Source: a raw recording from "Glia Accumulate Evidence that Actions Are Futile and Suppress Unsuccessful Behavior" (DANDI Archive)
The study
Paralysed larval zebrafish swim fictively in virtual reality; tail electrodes record swim commands while a forward-drifting grating prompts swimming. In closed loop each swim moves the grating backward; in open loop this feedback is withheld. The authors image calcium in neurons, radial astrocytes (glia) or both to study how the brain detects failing actions and switches behavioural state.

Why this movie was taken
It is one of many recordings in the collection, an excerpt placed around a randomly chosen stop in swimming, so it may be uneventful. Fish 20170228-4, 6 days old, light-sheet view from above, forebrain left, hindbrain right. Top: neurons; bottom: radial astrocytes. Left: fluorescence (brighter = more calcium); right: dF/F against each pixel's 20th percentile in the clip (white = +70% neurons, +42% glia), smoothed. The metadata list GCaMP6f for both channels despite two colours, so the exact indicators are unsure. Mean of 3 mid-depth planes, binned 6x6; no motion or bleaching correction. 118 frames, 0 to 74.2 s, about 0.63 s apart; scale not recorded. Open loop throughout. Grating drifts forward 0-9.8, 22.6-41.5 and 54.3-73.3 s, otherwise still. Swim bouts: 2 at 0.3-2.0 s, 9 at 22.7-33.1 s (strongest 28.7 s), 12 at 54.8-69.2 s.

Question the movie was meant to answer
How, where and when does calcium change in neurons and in radial astrocytes relative to grating motion, swim bouts and pauses?

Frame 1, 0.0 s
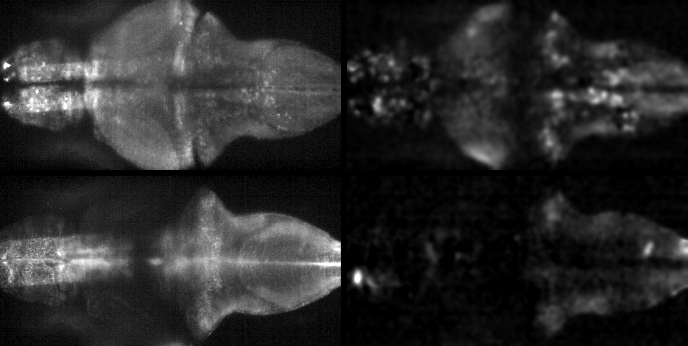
A larval zebrafish brain is holding its place against apparent water flow. Forward drift of the grating activates visual neurons in the pretectum and tectum. These drive hindbrain and spinal circuits that make fish swim to stabilise their position. Normally each swim is rewarded by backward visual motion; in this open-loop clip that feedback is withheld, so every swim fails. Radial astrocytes line the ventricles and send processes through the neuropil. In related work, noradrenergic neurons report such failure, glial calcium rises after a delay, and swimming is then suppressed (PMC12265949). The movie can test whether calcium follows that order here.

The clip opens partway through a bout of effort. The grating is already drifting, and neuronal calcium is above its clip baseline in the tectum, the cerebellar region, clusters beside the hindbrain midline and the caudal hindbrain tracts. The first listed bout comes only at 0.3 s, so some of this is probably carried over from earlier swims. The astrocytes are engaged too: calcium signal is about 8-9% above baseline in both lateral corners of the anterior hindbrain and about 6% along the flanks, with small hotspots in the forebrain and caudal hindbrain. A glial response to failures before the clip is therefore probably under way, though one frame cannot show whether it is rising or falling.

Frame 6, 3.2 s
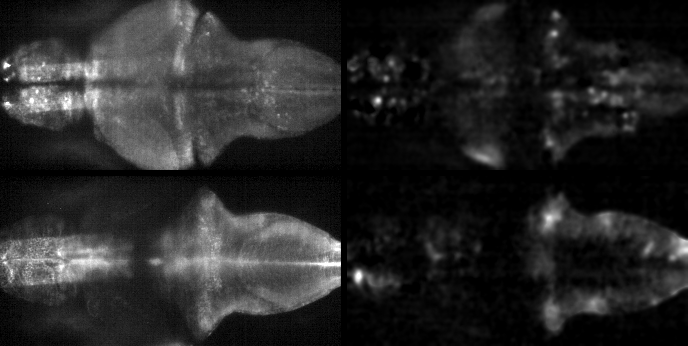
The hindbrain swim circuit fires with the two failed bouts and then falls quiet, while calcium in the lateral radial astrocytes keeps climbing. Neuronal calcium in the caudal hindbrain neuropil rises on both sides at 0.6 s, dips, rises again at 1.9 s and has largely faded by 3.2 s. Those two peaks fit the bouts, as expected if premotor axons and dendrites load calcium during each swim command. The tectum, most strongly its central part, and the cerebellar clusters also dim although the grating is still drifting, so visual motion alone does not sustain that activity.

The glial rise is steady and bilateral. The lateral corners of the anterior hindbrain go from about 8-9% to 14-17% above baseline and the flanks from 6% to 9-10%, while the central hindbrain stays dark and only a faint band starts to join the corners across the anterior midline. This build-up is compatible with summed noradrenergic input, but no noradrenergic cell is identified here. Because the glia were already elevated before the first listed bout, these two bouts cannot be taken as the start of the response.

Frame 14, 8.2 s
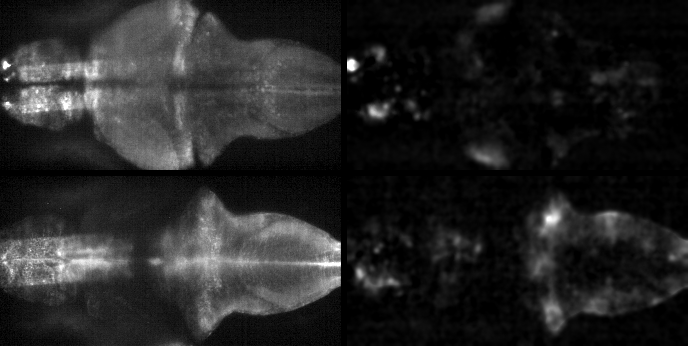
The fish withholds swimming although the grating still drifts, and its hindbrain separates into quiet neurons and high radial astrocytes. Neuronal calcium in the midline clusters, caudal neuropil and cerebellar region fades steadily until little remains by 7.6 s, as expected when swim commands stop and the indicator decays. The astrocytes do the opposite at first: the anterior lateral corners keep rising until about 5.7 s, almost four seconds after the last bout, reaching 21% above baseline on one side and 15% on the other, and then hold. The flanks level off and the caudal end dims. Glia nearer the midline rise later: the anterior hindbrain midline climbs from about 7% to 10%, and a one-sided patch at the forebrain-midbrain border from 4% to 6%. Sustained store release or slow clearance could explain the plateau. Glia staying high during a pause fits glial suppression of swimming, but the timing alone cannot show cause.

The lateral tectum stays elevated, more on one side, at somewhat over half its level during the bouts. In other work visual responses weaken in the passive state (PMC12889612), which is one possible reason. From about 6.3 s, neurons at the front of the forebrain brighten, first on one side and then on both, without a bout or stimulus change, probably spontaneous or olfactory-related activity.

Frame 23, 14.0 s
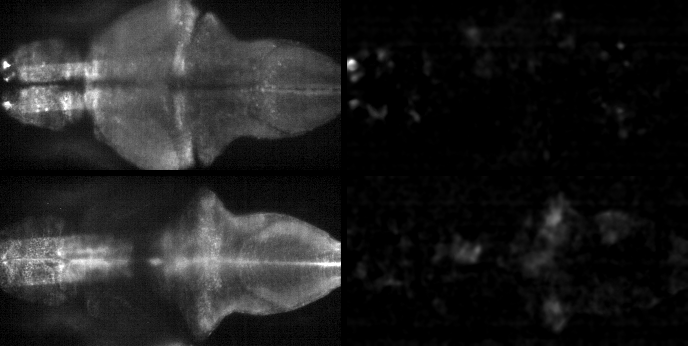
With the drift ending at 9.8 s, the visual neurons lose their drive, while the hindbrain astrocytes slowly clear their calcium. Both lateral tectal patches are still present at 8.9 s, weaken at 10.1 s and are nearly gone by 11.4 s. This fits motion-driven activity ending with the stimulus, followed by indicator decay.

A different neuronal patch then ignites in the tectum on one side only, slightly more anterior and medial. It appears by 10.1 s, peaks around 10.8 s with a weaker neighbouring patch, and has nearly vanished by 14.0 s. It is probably a spontaneous tectal assembly or a motion-offset response; one event cannot distinguish them.

The hindbrain glia show no matching transient. Their corners begin to fade at about 9 s, slightly before the drift stops, and then decline gradually, falling to about half their peak by 13-14 s, while their flanks almost disappear. Glial clearance therefore does not need the stimulus to end. With no drift to prompt swimming, the fish's stillness no longer tests glial suppression. The small glial patch beside the midline at the forebrain-midbrain border persists.

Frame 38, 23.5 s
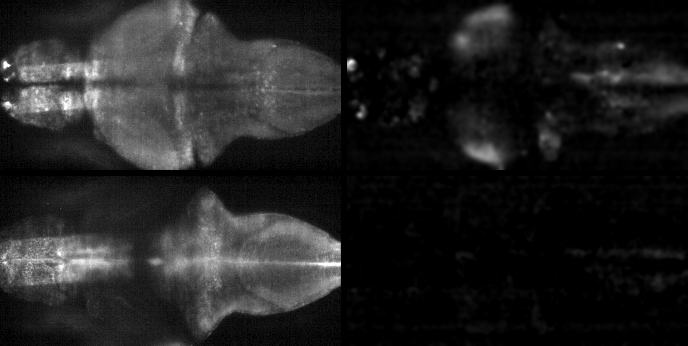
Renewed drift re-engages the visual-to-motor pathway, while the radial astrocytes, just back at rest, have yet to follow. During the still period the hindbrain glia finish clearing calcium: the anterior corners fade to near baseline by about 19-20 s, some 17 s after the last bout. The glial patch at the forebrain-midbrain border outlasts them but is almost gone by 21.6 s, so it too was decaying slowly. Neurons stay mostly quiet apart from scattered forebrain and hindbrain cells.

The caudal hindbrain tracts light up first, at 22.8 s, just after the first new bout, when the lateral tectum is still at rest and its centre barely raised. By 23.5 s the lateral tectum is bright on both sides and a cerebellar-region patch has joined, mainly on one side. The tracts probably report the swim command and the lateral tectum motion onset. The command came only about 0.1 s after drift began, so it may have been driven through a faster route such as the pretectum, or started spontaneously.

The anterior glial corners remain dark. A faint glial streak overlies the brightest neuronal tract, while the equally bright lateral tectum and cerebellar patch have almost no glial counterpart, so uniform bleed-through is an unlikely explanation.

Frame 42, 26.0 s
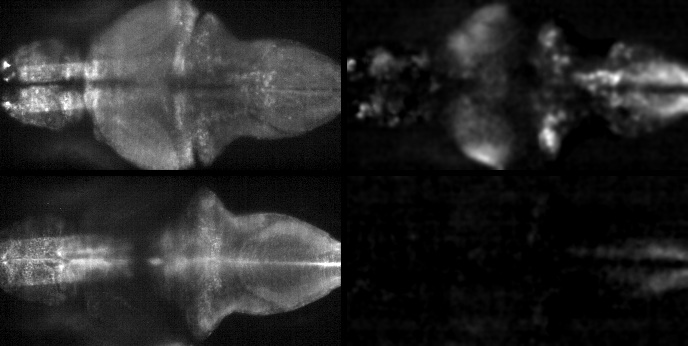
The hindbrain swim circuit repeatedly engages while the drift continues, and the cerebellar region builds a more sustained response. Neuronal calcium in the paired caudal tracts dips at 24.1 s, rises at 24.7 s, dips at 25.4 s and is strongest at 26.0 s, as expected if separate bouts reload premotor neuropil. Faint lateral hindbrain strips appear on both sides at the dips. The glial channel flickers in step at the same places although glial calcium there is still low, so swim-linked tissue movement is likelier than neurons active between bouts.

The cerebellar-region patch instead ramps up, and cells across the midline join it, so these neurons probably integrate visual drive and repeated motor signals. The lateral tectum stays active.

The anterior glial corners remain dark more than 3 s after swimming resumed, so a few failed bouts have not yet recruited them. Caudal paramedian glial streaks do strengthen, rising and dipping with the neuronal tracts. They are too strong for bleed-through: relative to the neuronal change they are about 0.4, against 0.06-0.08 in the lateral tectum and none in the cerebellar patch. A companion fish carrying only the glial indicator shows the same streaks at its bouts. They are therefore probably a fast local glial response, unless some swim neurons share the glial label or tissue movement contributes.

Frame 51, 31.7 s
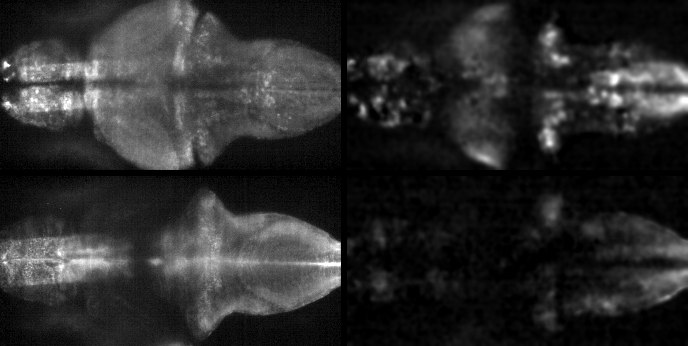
The radial astrocytes now join the failed swimming, about 7 s after drift and bouts resumed. Their anterior hindbrain corners are still dark at 27.9 s, emerge on both sides by 29.8 s, just after the strongest bout (28.7 s), and keep brightening as signal spreads along the hindbrain flanks. This delay fits glia summing repeated input, probably noradrenergic, until stores release calcium, though the single strong bout could instead be the trigger.

The corners overlie the cerebellar-region neurons, but those were bright seconds earlier and are stronger on the opposite side, so bleed-through cannot explain them. The flanks also hold their signal at 31.1 s, when the neuronal strips there have dropped sharply, and are brighter still at 31.7 s.

The caudal neuronal tracts peak at 26.6 s, weaken by 30.4 s and partly recover by 31.7 s, while midline clusters become more balanced across the two sides. Swim drive therefore continues as the glia rise; any suppression has yet to take hold. A faint forebrain glial increase is uncertain.

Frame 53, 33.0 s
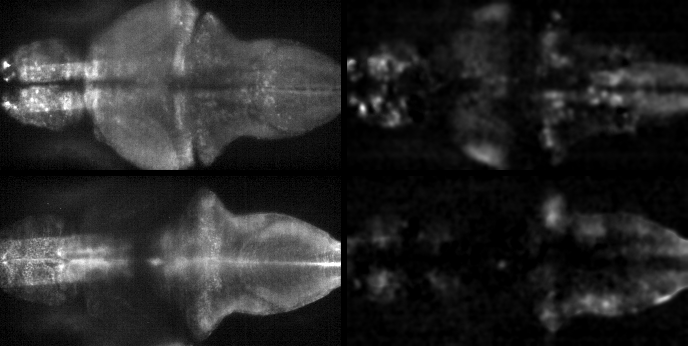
The hindbrain's two cell populations now move in opposite directions: swim-related neurons lose calcium while the radial astrocytes continue to gain it. The caudal neuronal tracts dim sharply by 32.3 s and slightly further by 33.0 s, and the midline clusters and cerebellar-region cells weaken with them. Swim drive is therefore probably falling as this series of bouts ends near 33.1 s, although a gap between bouts would look the same. The lateral tectum stays active under the continuing drift, so visual input has not simply disappeared.

The glial corners brighten over the same interval, one more than the other, and patches strengthen along both flanks behind them. This order fits accumulated glial calcium helping to end swimming, perhaps through inhibitory neurons, but correlation alone cannot show that. The paramedian caudal glial streaks instead fade with the neuronal tracts. Since bleed-through was too weak to explain these streaks, the hindbrain glia probably carry two signals, a fast one locked to swimming and a slow one that accumulates. Paired forebrain glial patches persist, making that weak rise more credible, and the bright forebrain neurons give too little bleed-through to account for it.

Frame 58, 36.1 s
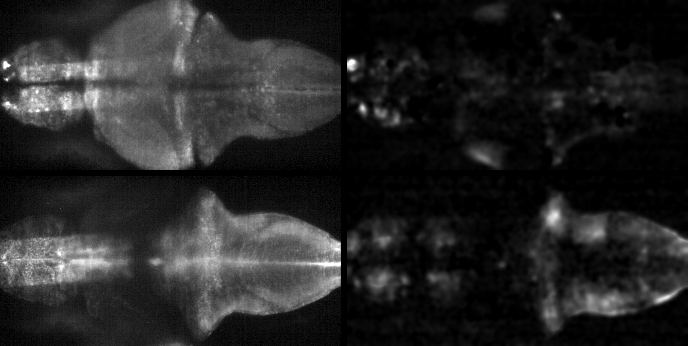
The fish stops swimming although the drift continues, and its hindbrain switches from active neurons with rising glia to quiet neurons with glia that rise further. The caudal tracts and midline clusters flare once more at 33.6 s, just after the last bout, then lose most of their calcium by 34.9 s. The falling drive at 33.0 s was therefore only a gap between bouts. The lateral tectum stays active, so the fish still receives visual motion, but at roughly half its level during swimming; its central part fades almost completely, perhaps because that activity followed swimming.

The astrocyte corners and flanks keep climbing for about three seconds after the last bout: the corners go from 9-11% above baseline at 33.0 s to 14-18% at 36.1 s. Glial calcium is thus only about two-thirds of this level when swimming stops. This fits glial suppression of swimming, without proving it, and shows that the glial signal does not need further bouts to grow. Two paired glial patches, in the forebrain and at its border with the midbrain, strengthen while most neurons there dim or stay dark, which argues against crosstalk and suggests wider glial recruitment. A thin rim in the neuronal channel along one hindbrain flank is more likely tissue shift than new firing.

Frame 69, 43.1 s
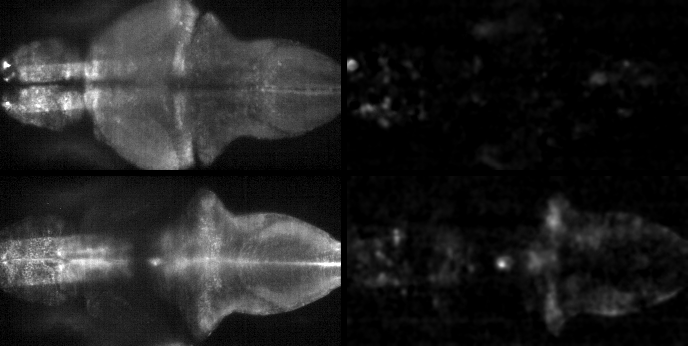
The fish stays passive through the last 8 s of drift, while its astrocytes clear the lateral hindbrain signal and calcium rises later near the midline. Both flanks fade from about 38-39 s and are at roughly half their peak or less by 43.1 s. The corners decline a little more slowly, and the paired forebrain patches break up. If glia do hold back swimming, their effect outlasts the flank peak or depends on the slower corners.

A compact glial spot ahead of the hindbrain, faint until now, instead brightens from 38.7 s and is strong from 40.0 s, as the anterior hindbrain midline just behind it strengthens. No matching neuronal signal explains them, so calcium may spread medially or these glia may respond more slowly.

Lateral tectal neurons hold until about 41.3 s, start to drop at 41.9 s and are nearly dark by 43.1 s, again following drift offset. Only a faint one-sided tectal patch remains then, far weaker than the earlier burst. Forebrain neurons flare on both sides at 40.0-41.3 s, before offset, so probably spontaneously. The neuronal-channel rim vanishes at 40.0-40.6 s, while the glial flank beside it is still near 80% of its peak, and returns faintly at 41.9 s, so bleed-through does not explain it and tissue shift probably does.

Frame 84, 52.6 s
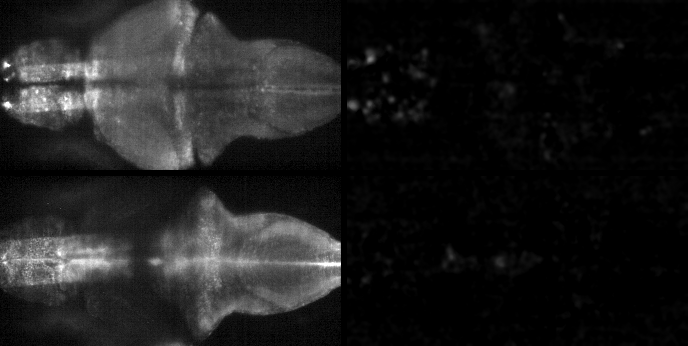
With the grating still and no swim commands, the radial astrocytes finish clearing their calcium, so the brain nears the next drift with its glia almost reset. The hindbrain flanks and anterior corners fade together, are faint by 48.2 s and nearly gone by 50.7 s. That is about 17 s after the last bout, and the corners reach half their peak about 11 s after it, much as in the first round. Glial pumps may therefore set a fairly constant recovery time, though two rounds are few, and the first began before the clip, so the number of bouts behind it is unknown. Resting brightness matches that before the second drift, so bleaching does not explain the return.

The midline glia again recover last: the compact spot ahead of the hindbrain stays near its peak until about 46-47 s, then declines and is still faintly visible at 52.6 s, as is a small patch near the forebrain-midbrain border. Their late rise and late fall favour slower local handling.

Hindbrain neurons are nearly silent, while scattered forebrain cells keep flickering, probably spontaneously. A weak one-sided tectal patch lingers until about 46.3 s after drift offset, on the same side as the earlier burst, which keeps a motion-offset response possible.

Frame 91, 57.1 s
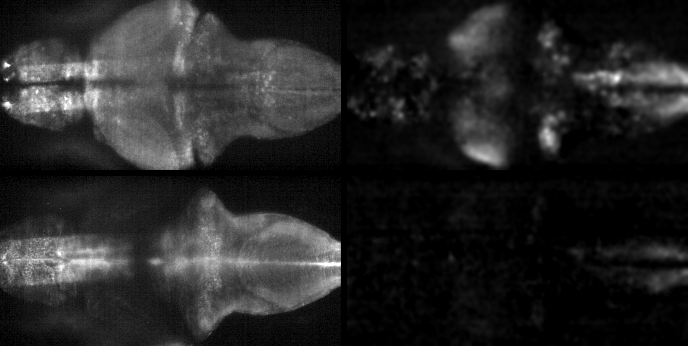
A third round of drift restarts the visual-to-motor pathway in much the same sequence, this time with the radial astrocytes fully reset. Neurons outside the forebrain are still nearly silent at 54.5 s, just after drift onset. By 55.2 s, after the first bout, the lateral tectum is bright on both sides and the paired caudal tracts and cerebellar-region cells have begun to rise, so visual and swim-related drive start too close together to separate here.

The caudal tracts dip at 56.4 s, when paired lateral hindbrain strips appear, then rise strongly at 57.1 s as the strips weaken. This opposition repeats the second round, as swim-linked tissue movement would. The cerebellar-region cells strengthen, more on one side, compatible with integration of repeated motor signals.

The midline glial patches have cleared and the anterior corners stay dark, so slow recruitment has not begun. Caudal glial streaks still rise and dip with the neuronal tracts, in the same proportion as before, while the bright tectum has almost no glial counterpart. This again favours a fast local glial response over crosstalk.

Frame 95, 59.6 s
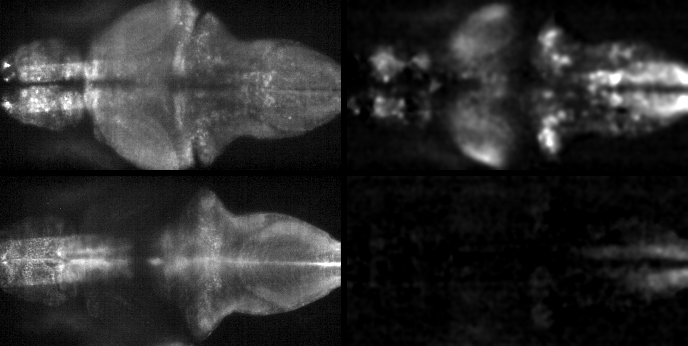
The hindbrain swim circuit moves from separate responses to sustained drive, while the radial astrocytes remain in their lag phase. Neuronal calcium in the paired caudal tracts and midline clusters steps up by 58.3 s and stays high to 59.6 s without the earlier deep dips, probably because bouts now recur faster than calcium and the indicator recover.

Cerebellar-region cells strengthen on both sides and become more balanced, fitting accumulation of motor and visual signals. By 59.6 s, scattered lateral hindbrain cells also brighten while the tracts are still active; unlike the diffuse strips they are compact, so some real firing there is likely. The lateral tectum holds steady under continuing drift, and paired forebrain clusters brighten for unknown reasons.

Nearly 5 s after the first bout, the anterior glial corners show at most a slight trace, consistent with the second round's delay. The caudal glial streaks rise to a plateau together with the neuronal tracts but lack a counterpart to the brightest midline cluster, which again makes crosstalk a poor explanation.

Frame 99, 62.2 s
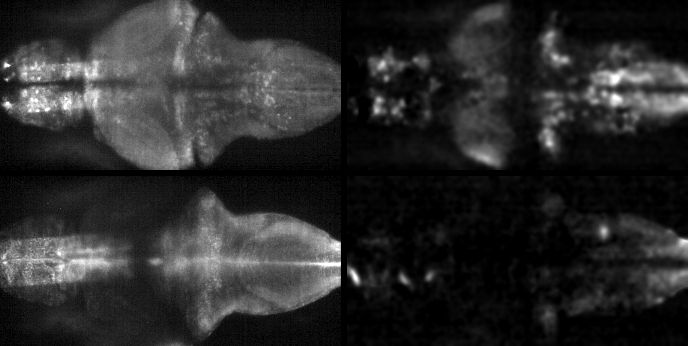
The radial astrocytes begin their third response to failed swimming. A faint signal appears along the caudal hindbrain flanks from 60.2 s and spreads on both sides, and the anterior corners emerge weakly by 61.5-62.2 s. This is about 5-7 s after the first bout, close to the lag in the second round, and fits slow summation of repeated, probably noradrenergic, input. The flanks slightly precede the corners here, so recruitment need not start at the corners.

The caudal neuronal tracts peak near 60.2 s and then lose about 40% of their signal as the glial flanks brighten, so crosstalk cannot explain the flanks. The paramedian glial streaks fall much less than the tracts, probably because slow glial calcium is now adding to their fast component.

Some glia also signal locally: a compact spot appears on one flank at 61.5 s, and small one-sided forebrain spots appear from 60.9 s and strengthen without a clear neuronal match. These are probably individual cells or processes releasing stored calcium ahead of the wider response. The lateral tectum dims somewhat despite continuing drift, in step with the tracts and its own central part, so part of its activity probably depends on swimming.

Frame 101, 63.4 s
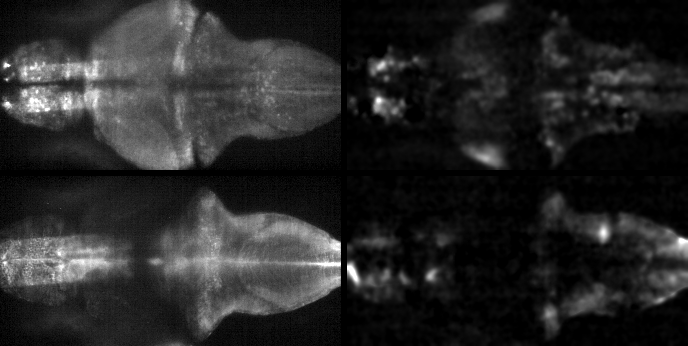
The hindbrain swim neurons lose drive while the radial astrocytes accelerate into a wider response. Calcium in the paired caudal tracts and midline clusters falls steeply from 62.2 to 63.4 s, and the cerebellar-region cells dim with them. This fits a pause between bouts followed by calcium and indicator decay. It is not the end of the series, since bouts continue until 69.2 s.

Over the same 1.2 s the glial corners and flanks brighten on both sides, with the corners roughly doubling, so the glial rise does not track moment-to-moment motor activity. Glial inhibition could be lengthening the pause, but an ordinary gap would look the same. The local flank spot persists and strengthens, and forebrain glial signal spreads from one-sided spots to weak patches on both sides.

The lateral tectum holds most of its signal under drift while its central part fades with the motor tracts, so swim-related input probably reaches mainly the centre. The neuronal-channel rim stands out as the tracts fall, the same opposition seen at earlier dips, which again suggests swim-linked tissue shift.

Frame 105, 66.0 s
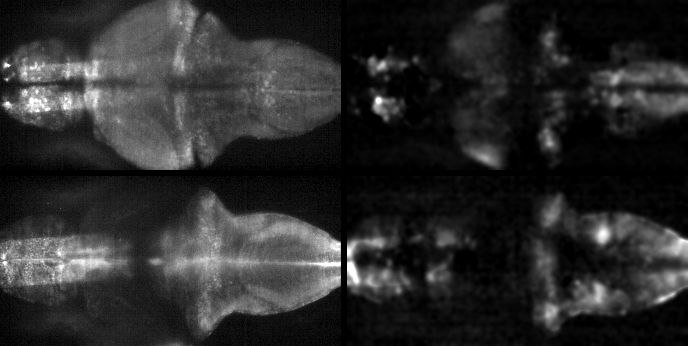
The hindbrain can still generate a strong swim command while its radial astrocytes are well into their calcium rise. Caudal tracts and midline clusters fade until 65.3 s, then the tracts flare on both sides at 66.0 s, together with cerebellar-region cells that had nearly gone dark. This fits a new bout after a pause of 2-3 s. Glial calcium at this level is therefore not sufficient to block swimming, although it could be lengthening the gaps.

The astrocytes gain steadily through pause and bout alike. Corners and flanks brighten, a band joining the corners across the anterior hindbrain emerges by 65.3 s while the neurons there are dim, and forebrain glia fill in on both sides. This suggests a shared, probably neuromodulatory, drive rather than crosstalk.

The neuronal-channel rim vanishes at 66.0 s although the glial flank stays bright, so bleed-through is a poor explanation; swim-linked tissue shift is likelier. A one-sided tectal patch at 65.3 s, during steady drift, shows that such bursts need no motion offset.

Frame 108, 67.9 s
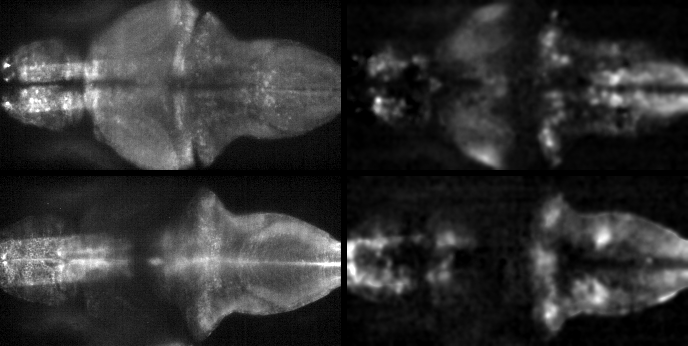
The hindbrain swim circuit holds a renewed burst of activity while radial astrocyte calcium is high, so the two states now coexist rather than replace each other. Calcium in the caudal tracts stays up from 66.0 to 67.9 s, and the midline clusters and cerebellar-region cells brighten further, probably because closely spaced bouts reload them before calcium clears. If glia are suppressing swimming, their effect must be delayed, graded or dependent on a higher level. This also weakens the idea that they were steadily lengthening the gaps.

Lateral hindbrain strips reappear on both sides by 66.6 s and persist beside the active tracts, so they do not strictly alternate with them. The central tectum strengthens with the motor tracts, supporting its swim-related input.

The astrocytes are still gaining calcium during these bouts. The corners rise from 12% and 17% above baseline to 15% and 20%, the flanks and their hotspots creep up, and the largest relative gains are near the midline: the anterior hindbrain band goes from 10% to 15% and one forebrain-midbrain border patch from 6% to 10%. Forebrain neurons change little overall while glia there stay bright, so crosstalk remains unlikely.

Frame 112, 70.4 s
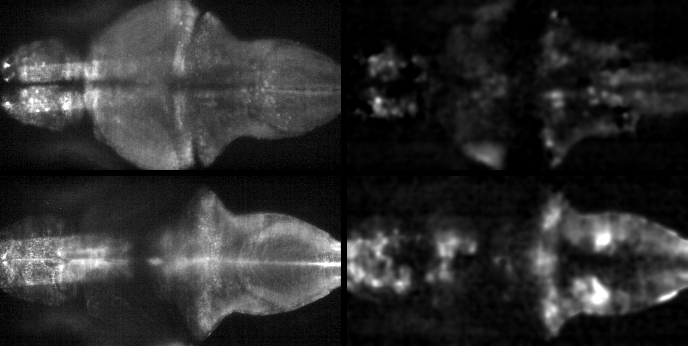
The fish stops swimming while the drift continues, and its hindbrain again switches to fading neurons with high radial astrocyte calcium. The caudal tracts hold until 69.1 s, around the last bout, then fall sharply by 70.4 s. Cerebellar-region cells and much of the tectum dim too. The central tectum loses about half its signal and the lateral patches more than 40%, leaving both lateral patches lit but one clearly stronger, so part of the tectal response probably depended on swimming. Some midline cells fade more slowly, perhaps because they clear calcium slowly or keep firing.

The astrocytes keep gaining: both flanks and their compact hotspots brighten, the corners nearly level off, and a faint patch emerges near the midline ahead of the hindbrain from about 69.1 s. The one-sided forebrain-midbrain border patch almost doubles, from 10% to 19%. Swimming thus ends when the lateral hindbrain glia are at their highest so far in this round, fitting a delayed or graded suppressive effect without proving it.

The lateral hindbrain strips flicker between frames and merge into the flank rim by 70.4 s, which fits swim-linked tissue shift better than separate neuronal activity.

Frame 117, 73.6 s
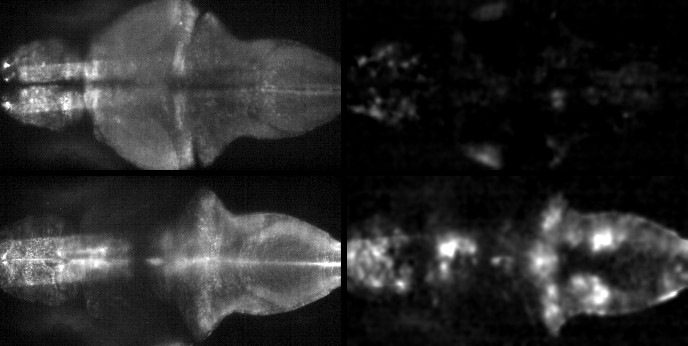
The fish stays passive through the last seconds of drift while its radial astrocytes remain high, and glial calcium keeps rising near the midline as the hindbrain flanks level off. The caudal neuronal tracts and most cerebellar-region cells lose nearly all signal by about 72.3 s. A pair of anterior midline cells decays more slowly, perhaps from residual firing. The lateral tectum stays active on both sides, faintly on one. Visual motion still reaches the brain, but swim commands do not follow.

The glial corners and flank hotspots largely hold as the diffuse flank signal, especially caudally, begins to fade. The forebrain-midbrain border patch (19% to 29% above baseline), the midline hindbrain (18% to 24%) and the spot ahead of it brighten instead, without matching neurons. This repeats the late medial phase of the earlier rounds, probably reflecting slower local responses or spread between glia. Two full rounds now show failed swimming, glial calcium delayed by seconds, then passivity, and the first, already under way when the clip began, ended the same way. That is consistent with glial suppression, not proof. Drift ended at 73.3 s, too recently to judge its effect.

